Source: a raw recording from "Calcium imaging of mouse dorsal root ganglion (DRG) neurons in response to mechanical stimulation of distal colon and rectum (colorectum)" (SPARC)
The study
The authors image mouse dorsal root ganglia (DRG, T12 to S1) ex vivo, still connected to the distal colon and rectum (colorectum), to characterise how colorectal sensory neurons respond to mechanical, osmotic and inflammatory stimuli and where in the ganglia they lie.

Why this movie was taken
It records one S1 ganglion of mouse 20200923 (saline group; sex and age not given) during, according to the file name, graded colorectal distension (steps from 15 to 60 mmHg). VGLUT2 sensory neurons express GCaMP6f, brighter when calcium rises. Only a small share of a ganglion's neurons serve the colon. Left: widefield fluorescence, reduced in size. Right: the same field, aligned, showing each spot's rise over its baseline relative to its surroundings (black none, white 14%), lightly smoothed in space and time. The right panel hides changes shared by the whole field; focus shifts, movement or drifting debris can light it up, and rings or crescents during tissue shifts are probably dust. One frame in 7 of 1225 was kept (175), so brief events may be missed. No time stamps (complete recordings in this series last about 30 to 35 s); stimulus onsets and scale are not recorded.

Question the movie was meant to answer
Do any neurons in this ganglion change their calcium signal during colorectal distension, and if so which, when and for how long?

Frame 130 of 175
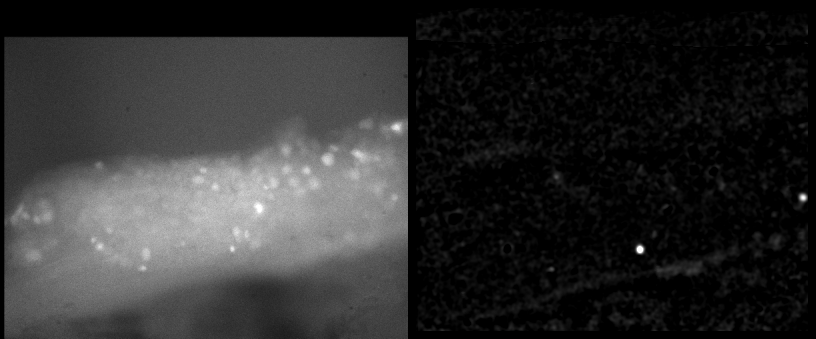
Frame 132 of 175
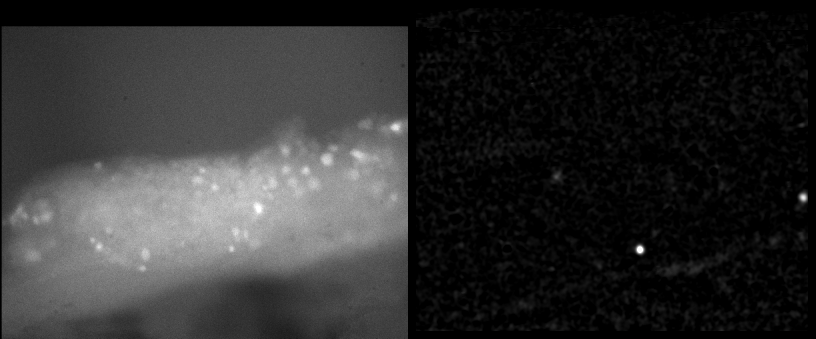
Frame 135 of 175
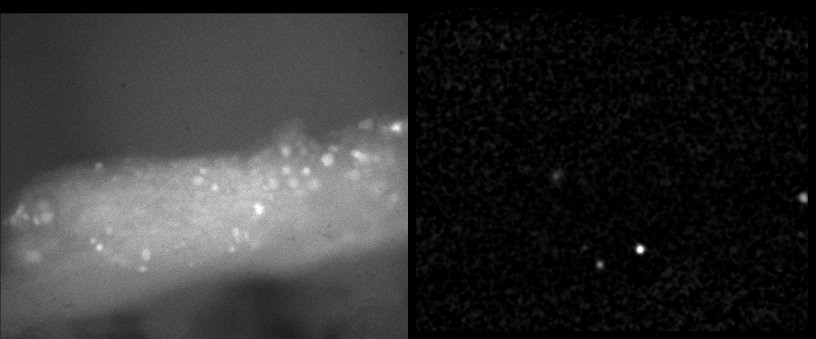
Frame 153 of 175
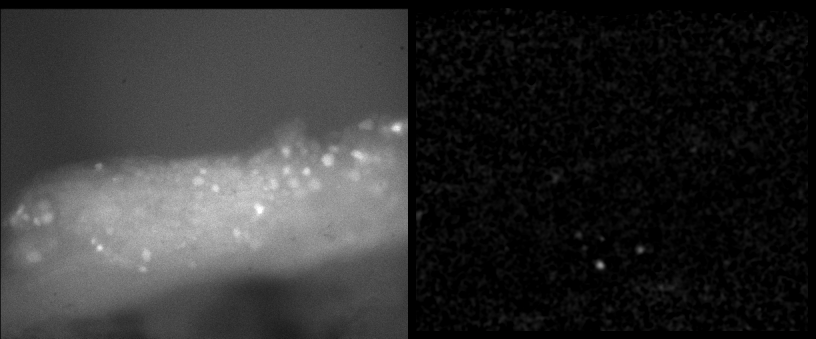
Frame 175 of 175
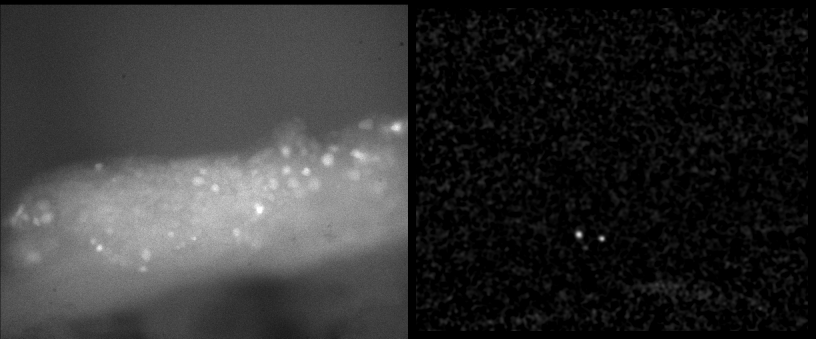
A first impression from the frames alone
A neuron silent through three steps fires a strong transient straddling the end of the largest step. Frames: no signal through the first three steps. The close-up has a faint trace in its place at 132, it is modest at 135, strong at 140-145, halved near 153 and almost gone by 160. It rises while the later-recruited and far-edge neurons fall. The notes report that in a second recording the same soma began about 0.8 s before the return, so a pure off-response is unlikely. Inference: a very high-threshold afferent with seconds-long delay, one driven by a reflex contraction, or one excited by stretch-released mediators. Standard classes based on onset threshold and adaptation do not readily describe a long-delay response that peaks after unloading.

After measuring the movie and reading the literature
Gut-ganglion neuron brightens mostly after largest stretch ends
In both recordings (2 of 2) of one mouse ganglion, one small neuron stayed quiet through three rising colon-stretch steps, then brightened around the end of the largest step and peaked about two seconds or more after release; why is untested.

The decisive tests are missing: no pressure trace, no longer or reversed steps, no unstimulated run, no blocker, no colonic label. The timing test that could be run is split: the neuron starts before release in one of two recordings.

What is seen is solid. A small neuron near the lower margin of this S1 ganglion does nothing during the first three colon distensions and then brightens strongly around the end of the fourth, in both recordings. The ganglion shifts with each distension, so its displacement times the steps: in the main movie the last runs from frame 108 to 131. The soma varies by 0.6% until then, peaks at 22% at frame 142 and is near 4% at 160. Taking the published 5-s step, one kept frame is about 0.2 s. The rise begins at the release or up to 0.5 s after it, depending on threshold, and brightness grows for about 2 s more.

It is not an optical artefact. After each earlier step the tissue returned to a similar place and the soma did not change. Of 388 random tissue spots one rose late, and it lay on another late cell; of 389 in the second recording, none. The soma does not saturate. The rise is in the unsmoothed panel, and keeping one frame in seven cannot create a transient lasting seconds.

The second recording is a separate run. The same soma is again silent through three steps and then reaches 45%, starting about 0.3-0.9 s before release and some 4-4.6 s into the step. This weakens a pure off-response. My estimate that only 5% and 14% of activity precedes release is soft, because the source paper warns that large GCaMP6f transients do not measure firing reliably.

The likeliest reading, at about 45%, is a neuron recruited slowly by the largest or accumulated distension. Contraction, released mediators or a slow high-threshold ending would fit; none was tested. Because 60 mmHg came last, threshold, accumulation and elapsed time cannot be separated.

Chance remains a rival: a second burst within a second of the same protocol moment has odds of about 6%. Two neighbouring cells light up late in the main movie only, but a clearly distension-linked neuron is also missing from the second recording, so focus may explain that. Outflow exciting a shear-sensitive ending also remains.

Four other distension movies show no such cell, but no convincing responders either. The nearest paper I opened, PMC6513768, uses the same preparation and classes cells by threshold. Only the timing, in one neuron, would be new. My literature search was limited and trace figures were unavailable.

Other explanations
1. Spontaneous or stimulus-independent burst (~20%). For: two nearby cells show late activity in main only (peaks 15.1% and 14.5%; Lyr2 best 2.6% and 3.5%). Weakened: the later-recruited neuron, clearly distension-linked in main (23.5%), is also absent in Lyr2 (≤2.7%), so absence there may be focus, not spontaneity. Against: F4 fires once per run at nearly the same protocol point; a random match within ±1 s is ~6% (my estimate), not negligible.
2. Release or outflow-driven response, e.g. a shear-sensitive mucosal ending as fluid leaves (~20%). For: in main the onset is at or after release with every mask, and most brightness is post-release in both runs. Against: Lyr2 starts before the displacement falls; three earlier releases evoke nothing (≤0.64%).
3. Ordinary high-threshold neuron firing late in the step, with slow calcium handling (~12%). For: large transients are poor firing measures. Against: fluorescence rises 10-13 frames (~2-2.6 s) past release while other cells fall.
4. Contraction-driven muscular afferent: a version of the best reading; no contraction was measured.
5. Focus or motion artefact (~3%). Against: nothing at similar positions after steps 1-3; soma-sized disc; repeats at another focus. Dust spots do follow displacement, so the check can find artefacts.

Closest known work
Nearest opened: PMC6513768: same group, same ex vivo GCaMP6f preparation, 5-s steps at 15-60 mmHg, S1 cells included; classes by threshold; no delayed or post-release class in the passages read. Fig. 3B plots distension traces, not seen. What is left as new: only the timing, in one neuron.
PMC7991386 (opened): methods paper, same classes.
PMC6288476 (review, opened by keyword): serosal and mesenteric high-threshold, contraction-sensitive muscular, mucosal and silent afferents exist; no delayed response peaking after unloading in the passages returned.
PMC13254814 (bladder preprint, opened by keyword): type III afferents near silent until noxious pressure; different organ, no post-release peak in the passages returned.
PMC3791392 (opened by keyword): stretch-evoked calcium in colon endings with contraction blocked; no delay or offset response in the hits.
PMC3025511 (silent colorectal afferents): not open, not tested.

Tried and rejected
Simultaneous two-plane capture of one event: rejected, because step timing is shifted ~2 frames while the late tissue jump shifts the other way (161 vs 167), the deep neuron adapts differently, and F4 onset relative to release differs. Focus/motion: rejected at similar tissue positions. Saturation: rejected at the soma (182 and 237 of 255), although brighter pixels elsewhere in the field do reach 255. Projection, averaging or excerpting: the right panel is smoothed, but the rise is in the unsmoothed left panel, per frame; keeping 1 frame in 7 limits timing to ~0.2 s and could hide brief events, but cannot create a 3-4 s transient; no projection is used in the traces. Mask choice: five masks, onset ranges given. Other-movie scan gave noise, dust or motion-edge signals; late spots in L5 20200630 lie at the margin with crescents and are not counted. The first scan used the wrong layout for two movies and was redone.

